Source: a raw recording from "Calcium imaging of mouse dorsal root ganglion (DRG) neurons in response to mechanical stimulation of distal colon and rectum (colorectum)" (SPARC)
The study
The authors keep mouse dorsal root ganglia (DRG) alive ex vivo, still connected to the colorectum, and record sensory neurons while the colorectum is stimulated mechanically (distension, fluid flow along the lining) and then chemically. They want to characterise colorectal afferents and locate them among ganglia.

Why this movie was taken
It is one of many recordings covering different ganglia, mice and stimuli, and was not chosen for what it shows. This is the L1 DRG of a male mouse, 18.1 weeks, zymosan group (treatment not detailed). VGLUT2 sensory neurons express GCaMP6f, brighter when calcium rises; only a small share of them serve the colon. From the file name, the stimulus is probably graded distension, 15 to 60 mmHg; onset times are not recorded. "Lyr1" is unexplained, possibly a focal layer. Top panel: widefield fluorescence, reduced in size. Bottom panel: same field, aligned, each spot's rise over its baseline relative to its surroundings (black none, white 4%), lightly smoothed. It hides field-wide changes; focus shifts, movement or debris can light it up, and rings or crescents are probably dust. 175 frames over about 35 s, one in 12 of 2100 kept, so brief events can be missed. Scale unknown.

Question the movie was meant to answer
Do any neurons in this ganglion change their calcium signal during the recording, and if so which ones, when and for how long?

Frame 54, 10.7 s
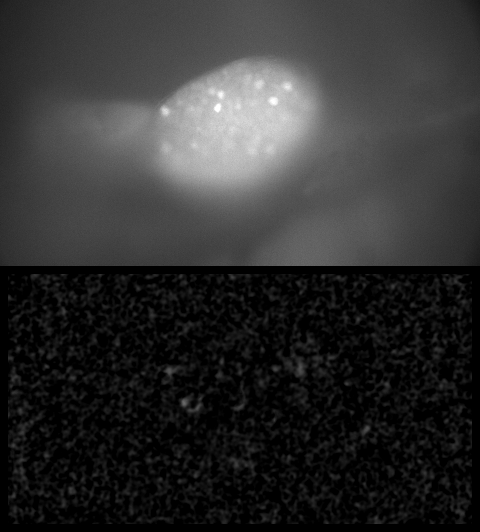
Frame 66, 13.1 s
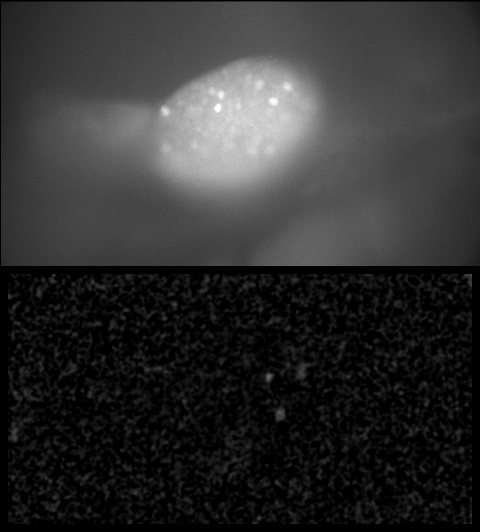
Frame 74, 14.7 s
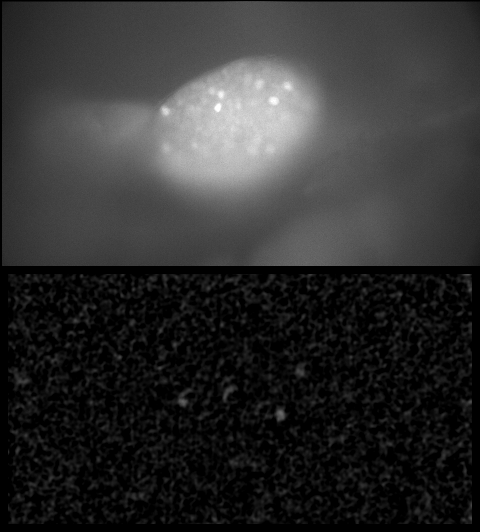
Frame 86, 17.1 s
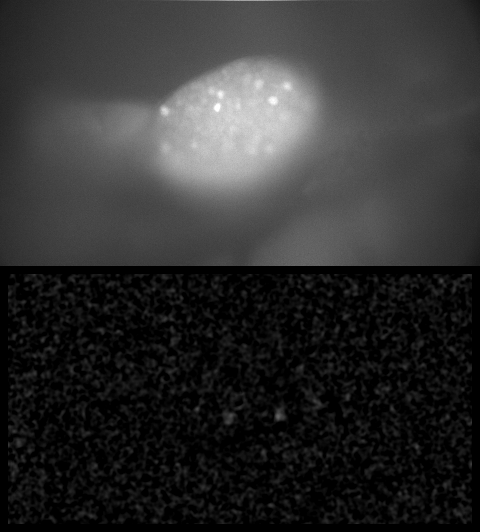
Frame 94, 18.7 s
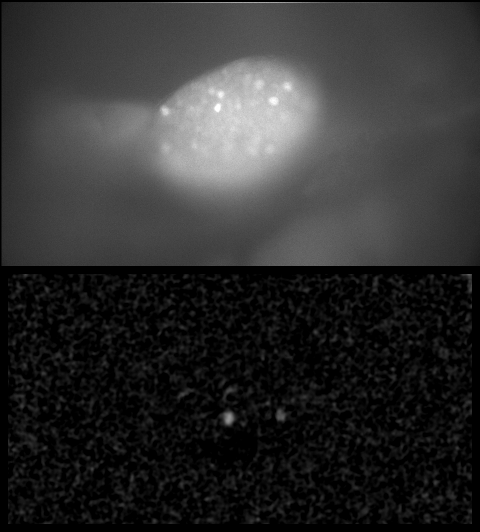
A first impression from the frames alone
Each of the first three releases is followed within about 1 s by a new calcium rise in a different neuron. Seen: the ganglion springs back at about 10.3-10.5, 17.1 and 23.5 s. A lower-half signal absent at 10.7 s is present by 10.9-11.1 s. The nerve-end lower neuron first appears at 17.1 s and climbs to 18.5 s. The third cell grows from a faint patch at 23.5 s to a peak near 24.5 s. The notes tested only for firing at stretch onset. Inference: these may be off-responses to deflation, rebound firing after axons are relieved of stretch, or responses to a gut contraction after release. Against it: a different cell responds each time, nothing new starts after the largest (fourth) release, and three coincidences among about five cells could be chance. A return movement can also reveal a signal that was already there.

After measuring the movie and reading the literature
Cell flickers match stretch release only by chance
Three sensory nerve cells seemed to light up in turn as stretch on the gut was released, but only one of them clearly started at a release, once in four, and a repeat recording of the same ganglion showed none, so coincidence with other activity is the likeliest reading.

What could not be tested comes first: there is no pressure trace, no unstimulated recording and no full-rate data, so the cause of any rise here is inference. The tests that could be run mostly went against the claim.

The first reader proposed that three neurons of this L1 ganglion each brightened within about a second of a stretch release. I measured the raw fluorescence panel and took releases from the moving black border. One of the three holds up, at one of four releases.

Cell B, nearer the nerve end, rises at release 2 by more than any of 172 control spots. I first fitted its onset before the release. Varying model, window and spot size puts it mostly at 16.6-17.0 s against a release at 17.0 s, so it coincides and the order is unresolved. It does not rise at the other three releases.

Cell A rises near release 1, by less than the largest control change. A start just after release is allowed by its fit, but it also rises before any visible pull and again in mid-pull.

Patch C was already climbing during pull 3, faster than all 68 controls. It went on climbing after release, was dimmed in pull 4 and rose again within it. Its apparent start at release is at least partly unmasking.

In Lyr2, the closest repeat, 0 of 9 onsets follow a release. Pooled over both movies, 2 of 16 do, against 2.25 expected (p=0.74). As a sham, the same release times laid on the shear movie catch 4 of 10 onsets, more than the 2 of 7 in the main movie.

Some results point the other way. At a 0.8% threshold the main movie gives 4 of 12 (p about 0.03); two of those are at release 4, where movement shifts controls by up to 2.8%. For the first three releases only, p ranges from 0.042 to 0.66 over nine settings, uncorrected. Few onsets mean low power.

I conclude that coincidence, with partial unmasking of C, is the best reading (about 75%). 'Ongoing' or spontaneous firing is an inference. The nearest study I opened, PMC6513768, classes colorectal neurons by their responses during stimuli; the parts of PMC7991386 I read do the same. Spontaneous DRG transients in inflammation are known (PMC11017743). What remains is one unreplicated event in B, not a finding. Full-rate data with pressure and repeated steps would decide whether B is off-responsive.

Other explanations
1. Off-response to deflation in different neurons each time: as a general rule, against it are 0 of 9 in Lyr2, C starting early, A also firing at other times. For B alone: one event of four releases, size above all controls, timing compatible. About 8% for any true off-response here.

2. Late response of B to pull 2: B drifts up during the pull (0.085 %/s, p=0.08; largest control slope 0.139, so not exceptional). About 10-15% for B.

3. Movement, focus or dust: accounts for crescents, much of C's change at pull 4 and the fourth-release steps. It does not readily account for B, a compact spot that keeps rising for 1.4 s while the tissue is still, or for A's rise before any pull.

4. Gut contraction after release: not testable, no pressure record.

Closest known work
Nearest: PMC6513768 (opened in part): same group, ex vivo colorectum-DRG GCaMP6f, 5-s distension steps and shear, four classes by on-response; my search words for release, spontaneous and rebound gave no match. Differs: lumbosacral, no release analysis seen.

PMC11017743 (opened by search words): spontaneous calcium transients in L4 DRG in inflammation, mostly defined by lidocaine block. Same kind of signal as inferred here; differs in being in vivo, GCaMP6s, paw.

PMC6971316 (opened by search words): lumbar splanchnic discharge returns to baseline after phasic distension; whole nerve, so rare off-units could be hidden.

PMC3791392 and PMC13254814, opened by search words: stretch-activated colon endings and bladder afferent classes; no off-response in the passages returned.

Left as new: nothing established; one unreplicated event in cell B.

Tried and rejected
My earlier statement that B may start 0.6-1.2 s before release: withdrawn, it depended on one fit. Re-registration left A, B and C traces essentially unchanged. Rebuilding the display panel failed (correlation 0.11), so all cell numbers come from the raw panel, which is reduced in size and 1 in 12 in time but not time-smoothed. That rules out the display's temporal smoothing as the source; subsampling limits timing to 0.2 s. The deposited stack was already aligned, so alignment error remains possible at releases. ROIs were picked by hand from bright spots; D was left out of the timing test because it moves with the pull, F was kept (one onset, at 29.8 s). A T12 spot with steps at releases is a motion dipole. The L6 cell starts near 17.8 s, before its release near 18.6 s, itself read from a noisy border. The step detector finds large rises elsewhere (3.9% in Lyr2).

